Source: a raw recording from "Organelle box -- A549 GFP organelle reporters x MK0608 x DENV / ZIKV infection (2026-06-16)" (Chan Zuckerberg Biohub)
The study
Live A549 human lung adenocarcinoma cells carrying a GFP organelle marker and an mCherry virus reporter are filmed with or without dengue or Zika virus, in the antiviral MK-0608 (an inhibitor of viral genome replication) or its solvent DMSO.

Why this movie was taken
It is one of 16 fields of Zika virus with 30 µM MK-0608; companion movies show Zika with DMSO and uninfected cells with either. Fields of one well may overlap and are not independent replicates. Top left: GFP-TOMM20 (mitochondrial outer membrane), maximum projection that may not span the whole cell depth. Top right: label-free phase, one plane. Bottom left: mCherry pAL17, a Zika translocation sensor; from general knowledge, not the record, such sensors sit on the endoplasmic reticulum and enter the nucleus when cut by viral protease. Bottom right: merge, GFP green, mCherry magenta. Spinning-disk confocal, 0.353 µm per pixel, gamma 0.7, brightest parts can saturate; no bleaching, drift or focus correction. Four frames, 0, 6, 12 and 18 h after the first; filming began a few hours after virus was added, dose not given. Cells can move, divide or detach unseen between frames.

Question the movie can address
Where is the sensor signal, and how do mitochondria and cells look, over 18 h with virus and drug?

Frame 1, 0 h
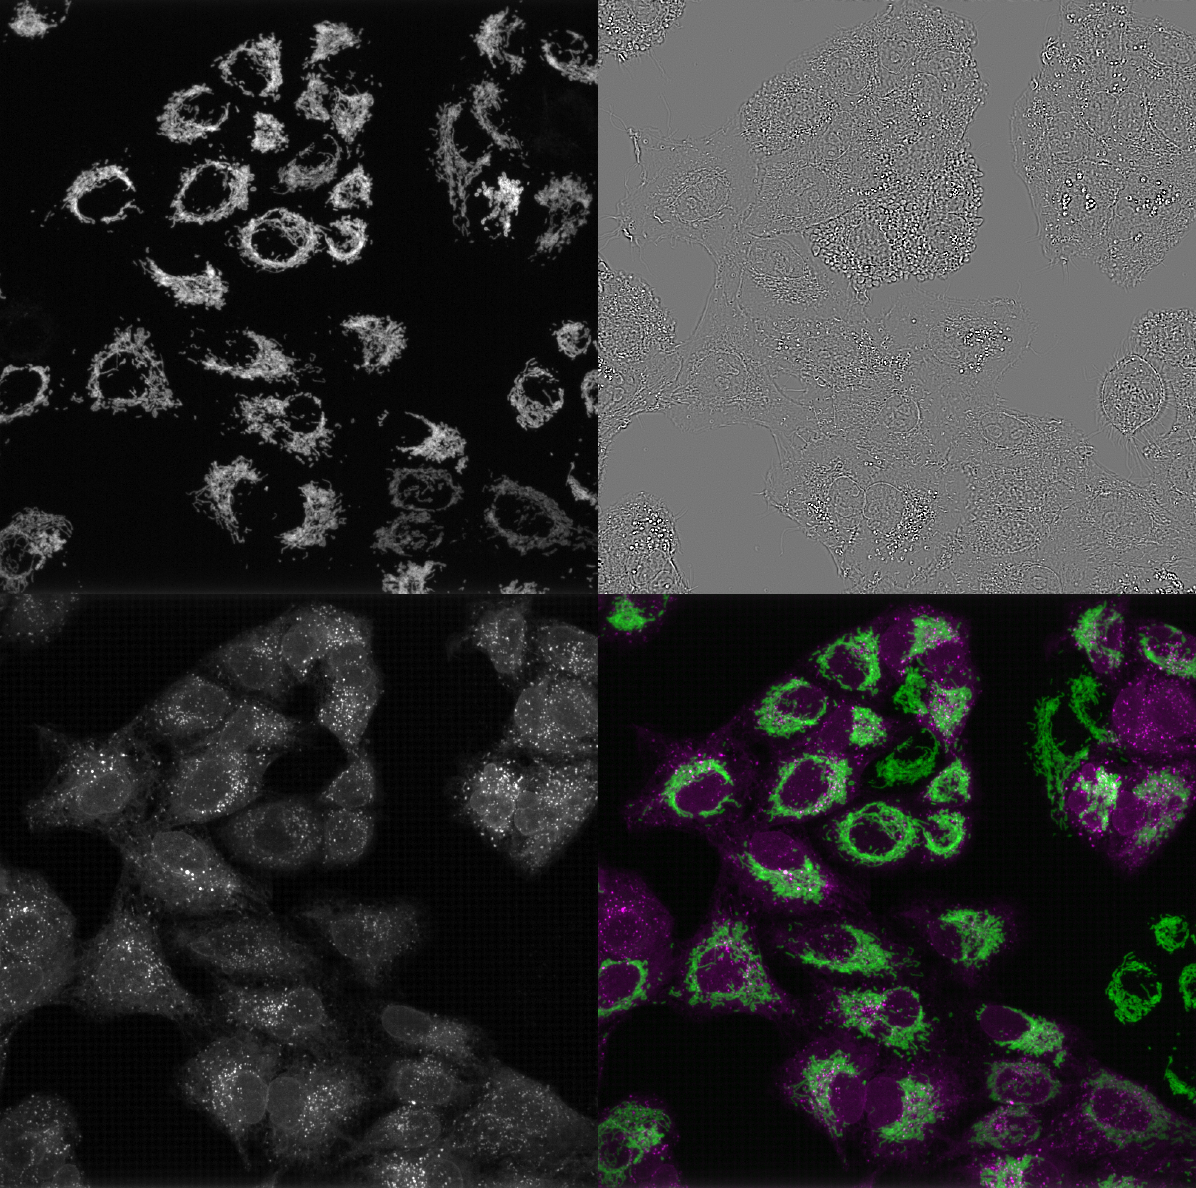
These A549 lung adenocarcinoma cells were given Zika virus a few hours ago, with MK-0608 present. Zika normally enters by endocytosis and its RNA is translated at the endoplasmic reticulum into a polyprotein, which the viral NS2B-NS3 protease helps cut; NS5 polymerase then copies the genome. MK-0608, a nucleoside analogue, should block that copying, leaving only the little protease made from incoming genomes. The pAL17 sensor tests this: cleavage should release mCherry into the nucleus.

At present the cells sit spread in epithelial islands with no widespread rounding. TOMM20 outlines dense filamentous mitochondria that ring the nucleus or cap one side of it, as in healthy cells. One cell in the upper right island is an exception, its mitochondria clumped and swollen beside large refractile droplets; similar clumped cells occur in uninfected companions, so this is probably individual stress rather than virus. Granules, perhaps lipid droplets or other vesicles, crowd some cells.

The sensor is diffuse in the cytoplasm, outlines some nuclei as an ER-linked envelope would, and forms bright puncta, possibly lysosomes or aggregates. Several nuclei already match or slightly exceed their cytoplasm. Uninfected cells, with or without drug, look the same, so this faint nuclear mCherry is most simply the sensor's baseline and not a sign of cleavage. Expression is also uneven: some TOMM20-positive cells at the right edge show almost no sensor, so they cannot report protease activity.

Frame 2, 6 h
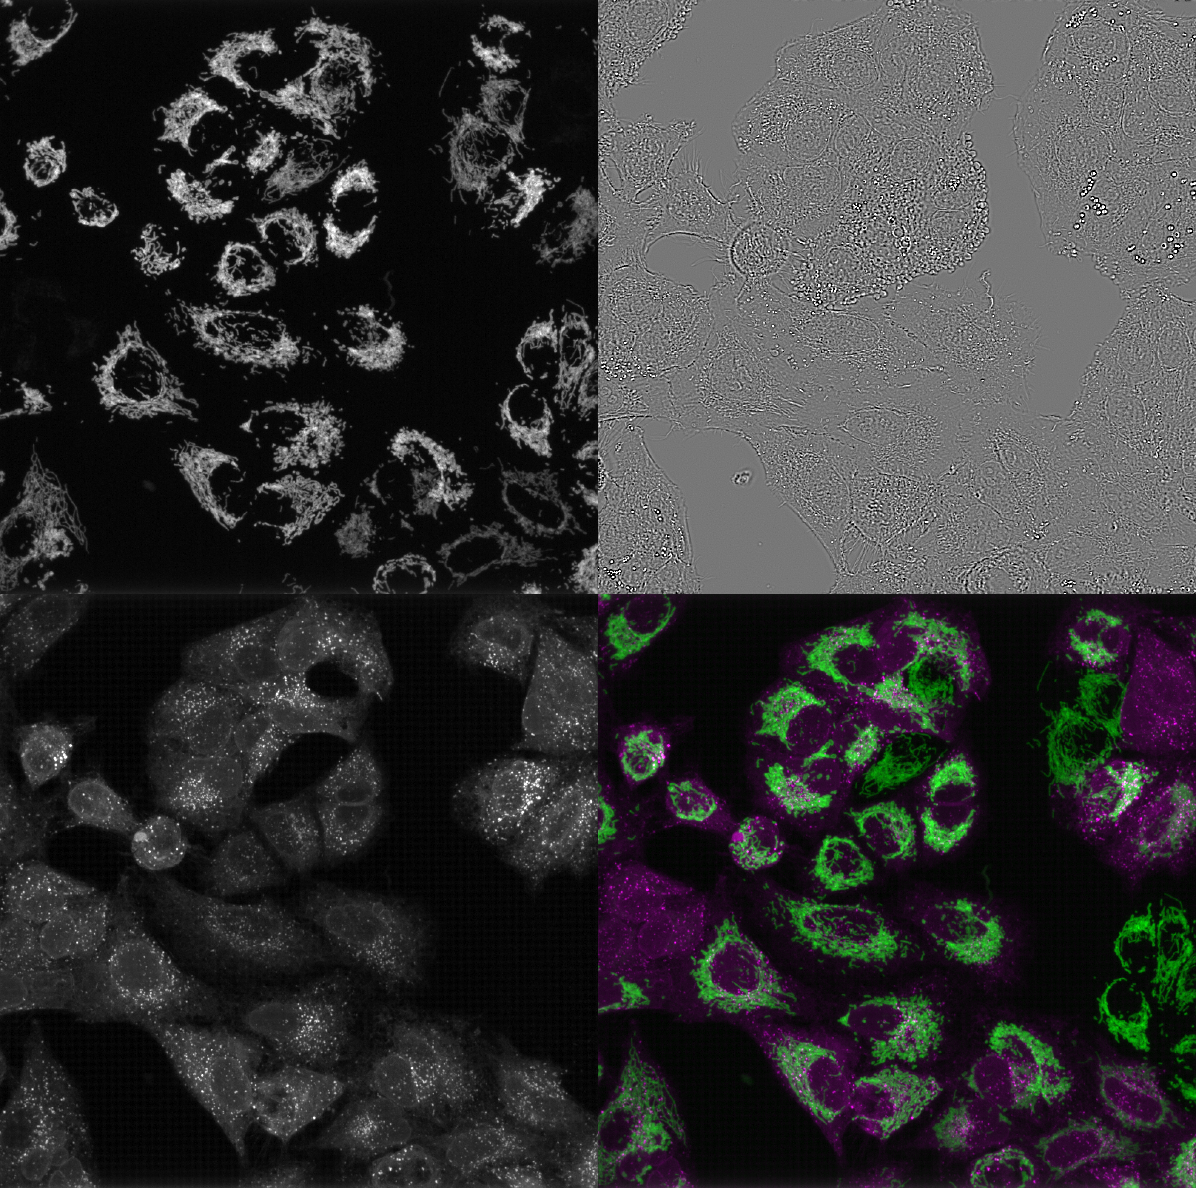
The cells remain viable and motile, with no sign that viral protease is releasing the sensor in quantity. mCherry stays mostly cytoplasmic and punctate, and the few nuclei that match or slightly exceed their cytoplasm are no more striking than at 0 h. This says nothing yet about the drug: in the Zika-with-DMSO companion nearly all nuclei are also unfilled at this time, so infection is probably still too young for either condition to show release. In Vero cells Zika RNA production begins only about 10 to 12 h after infection (PMC4862633).

Mitochondria are still largely filamentous, with long, separate strands in several lower cells, so there is no general fragmentation. The stressed cell in the upper right island, recognisable by its droplets and bright puncta, has mitochondria drawn into a band with some threads, but still dense; this is a change of shape and not clear recovery.

Left of the central island, a spread cell has given way to two small, compact ones, which may be its daughters. A neighbour is rounded but still attached, with short mitochondria scattered through it, and is probably in mitosis; early detachment is less likely. The sensor-poor cells at the right edge have flattened and spread, but still cannot report protease.

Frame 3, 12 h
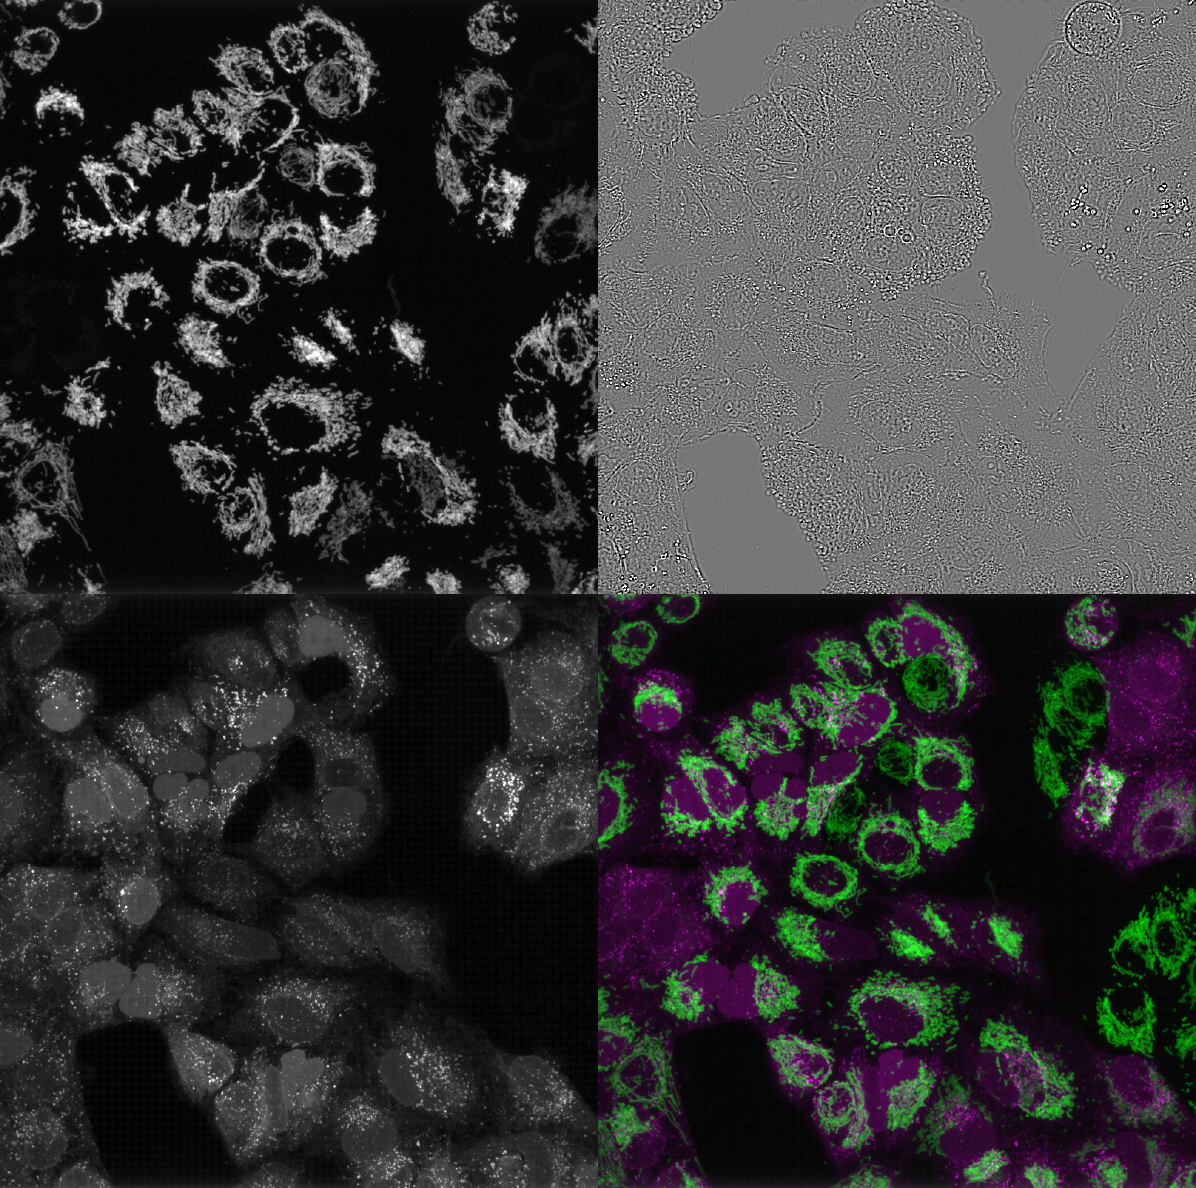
Zika protease has probably become active in many of these cells: smooth mCherry now fills numerous nuclei, about half of those sampled, most clearly in the upper and left-central cells, where it occupies the gaps enclosed by TOMM20. Uninfected cells in the same drug still keep the sensor cytoplasmic at this time, which argues against drug- or time-dependent leakage. MK-0608 is therefore not blocking infection completely, but it may be slowing it: two fields of this well each show about half as many clearly filled nuclei as a Zika-with-DMSO field, although one well per treatment cannot settle that. Several bright nuclei sit in close pairs, so infected cells may be passing virus to daughters. Other sensor-positive cells, including large ones at the left and upper right, still keep mCherry largely cytoplasmic, so the response is uneven.

A few filled nuclei are already lobed, with mitochondria packed into the hollow, as in many DMSO-treated infected cells. Mitochondria in several central cells have become shorter rods or compact caps beside the nucleus, while a lower-left cell keeps long strands. Compact caps are also common in uninfected fields, so crowding or stress could cause them. Cells have filled gaps left of the central island, and one at the upper right is rounded, perhaps in mitosis; there is no widespread detachment.

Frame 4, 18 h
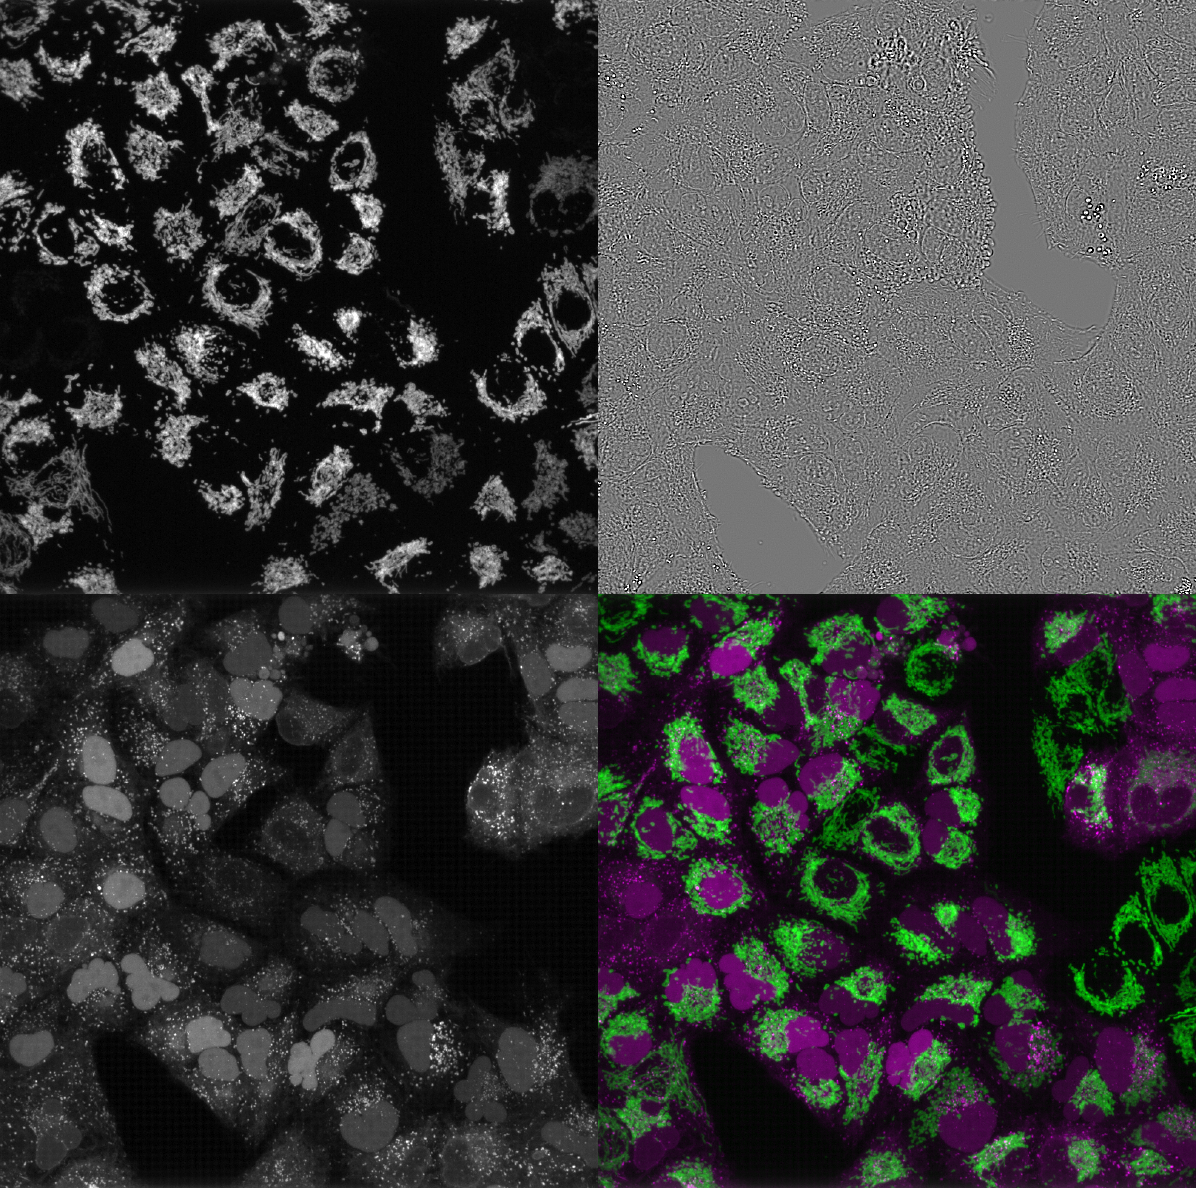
Sensor release has spread through most of the population, so Zika protease is very probably active despite MK-0608. Uninfected companions, with the drug or with DMSO, still hold their sensor in the cytoplasm at 18 h, so drug or elapsed time alone does not explain it. mCherry now fills most sensor-positive nuclei above their dimmed cytoplasm, with clearly filled nuclei nearly as common as in a Zika-with-DMSO field; any delay at 12 h has largely closed. The large upper-right cells that held it back at 12 h have filled, but at the left one large nucleus has filled and its neighbour has not. In the upper right island two adjacent bright cells, the droplet-rich one and its neighbour, still have nuclei darker than their cytoplasm, and several cells at the edge of the central island also hold out.

Many mCherry-filled nuclei are kidney-shaped or lobed, with compact mitochondria in or beside the hollow. DMSO-treated infected cells show the same shape strongly, and uninfected ones only occasionally. In A549 cells Zika replication vesicles gather on one side of the nucleus (PMC13288479), so such a cluster may be pressing on it; crowding or overlap could contribute. Mitochondria are more often short rods, though compact caps also occur without virus.

At the top, rounded mCherry-positive fragments beside vesiculated cytoplasm, near where a filled nucleus lay at 12 h, suggest a cell is dying. The rounded upper-right cell has probably re-spread, favouring mitosis. Most cells remain attached, and the gaps have narrowed.

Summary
After Zika enters a cell, its RNA is translated at the endoplasmic reticulum, and the NS2B-NS3 protease helps cut the resulting polyprotein. MK-0608 should stop genome copying, so protease should stay scarce and the sensor largely uncut. At 0 and 6 h mCherry is mainly cytoplasmic and punctate, but so it is in Zika-with-DMSO cells, so this early quiet reflects a young infection and cannot be credited to the drug. TOMM20 shows mostly filamentous mitochondria around or beside the nucleus. By 12 h many nuclei, often in neighbouring pairs, have filled with smooth mCherry, while other cells still keep it out. By 18 h most sensor-positive nuclei outshine their cytoplasm, so the protease has very probably been active despite the drug. Over the same period some mitochondria become shorter rods or compact caps, and many nuclei become lobed. The cells nevertheless stay mostly attached and fill much of the open space by migration, spreading and probably division. One cell appears to be dying at the top at 18 h.

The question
The sensor is mainly cytoplasmic at 0 and 6 h, nuclear in many cells at 12 h and in most sensor-positive cells at 18 h; sensor-poor cells at the right edge cannot report. Three uninfected fields, two with the drug and one with DMSO, keep the sensor cytoplasmic to 18 h, so leakage caused by drug or time is unlikely and protease escaping MK-0608 is the best explanation. A Zika-with-DMSO field has about twice as many clearly filled nuclei at 12 h as two fields of this well (32 against 16 and 14), but similar numbers at 18 h (42 against 34 and 38). The drug may therefore delay infection without stopping it, though one well per treatment and uneven cell density leave this provisional. Partial inhibition is plausible: in Vero cells the half-effective concentration in a virus yield assay was about 10 µM, with incomplete suppression at 22 µM (PMC4862633). Mitochondria shorten unevenly, but compact caps are also common in uninfected fields, so this change cannot be assigned to virus here. Most cells remain attached.

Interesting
First, many mCherry-filled nuclei at 18 h are kidney-shaped or lobed, with mitochondria in the hollow. The shape is striking in infected DMSO cells too and only occasional in uninfected ones, so it probably follows infection. Zika replication vesicles gather on one side of the nucleus in A549 cells (PMC13288479) and may be pressing on it; crowding or overlap could add to this. Confidence is moderate. Staining for double-stranded RNA, NS3, ER and lamin in three dimensions would test it.

Second, two adjacent bright cells in the upper right island keep their sensor cytoplasmic at 18 h, although nearby nuclei have filled. One has had clumped mitochondria and large droplets since 0 h. They may be uninfected, resistant or slow. The contrast is clear, its cause is not. Longer imaging, then NS3 staining of those cells, would decide.

Third, bright nuclei often sit in pairs or clusters at 12 and 18 h. Daughters may inherit infection, or virus may spread locally; crowding could also produce pairs. Confidence is low with six-hour gaps. Imaging every 10 to 15 minutes with lineage tracking, with and without neutralising antibody, would separate these.

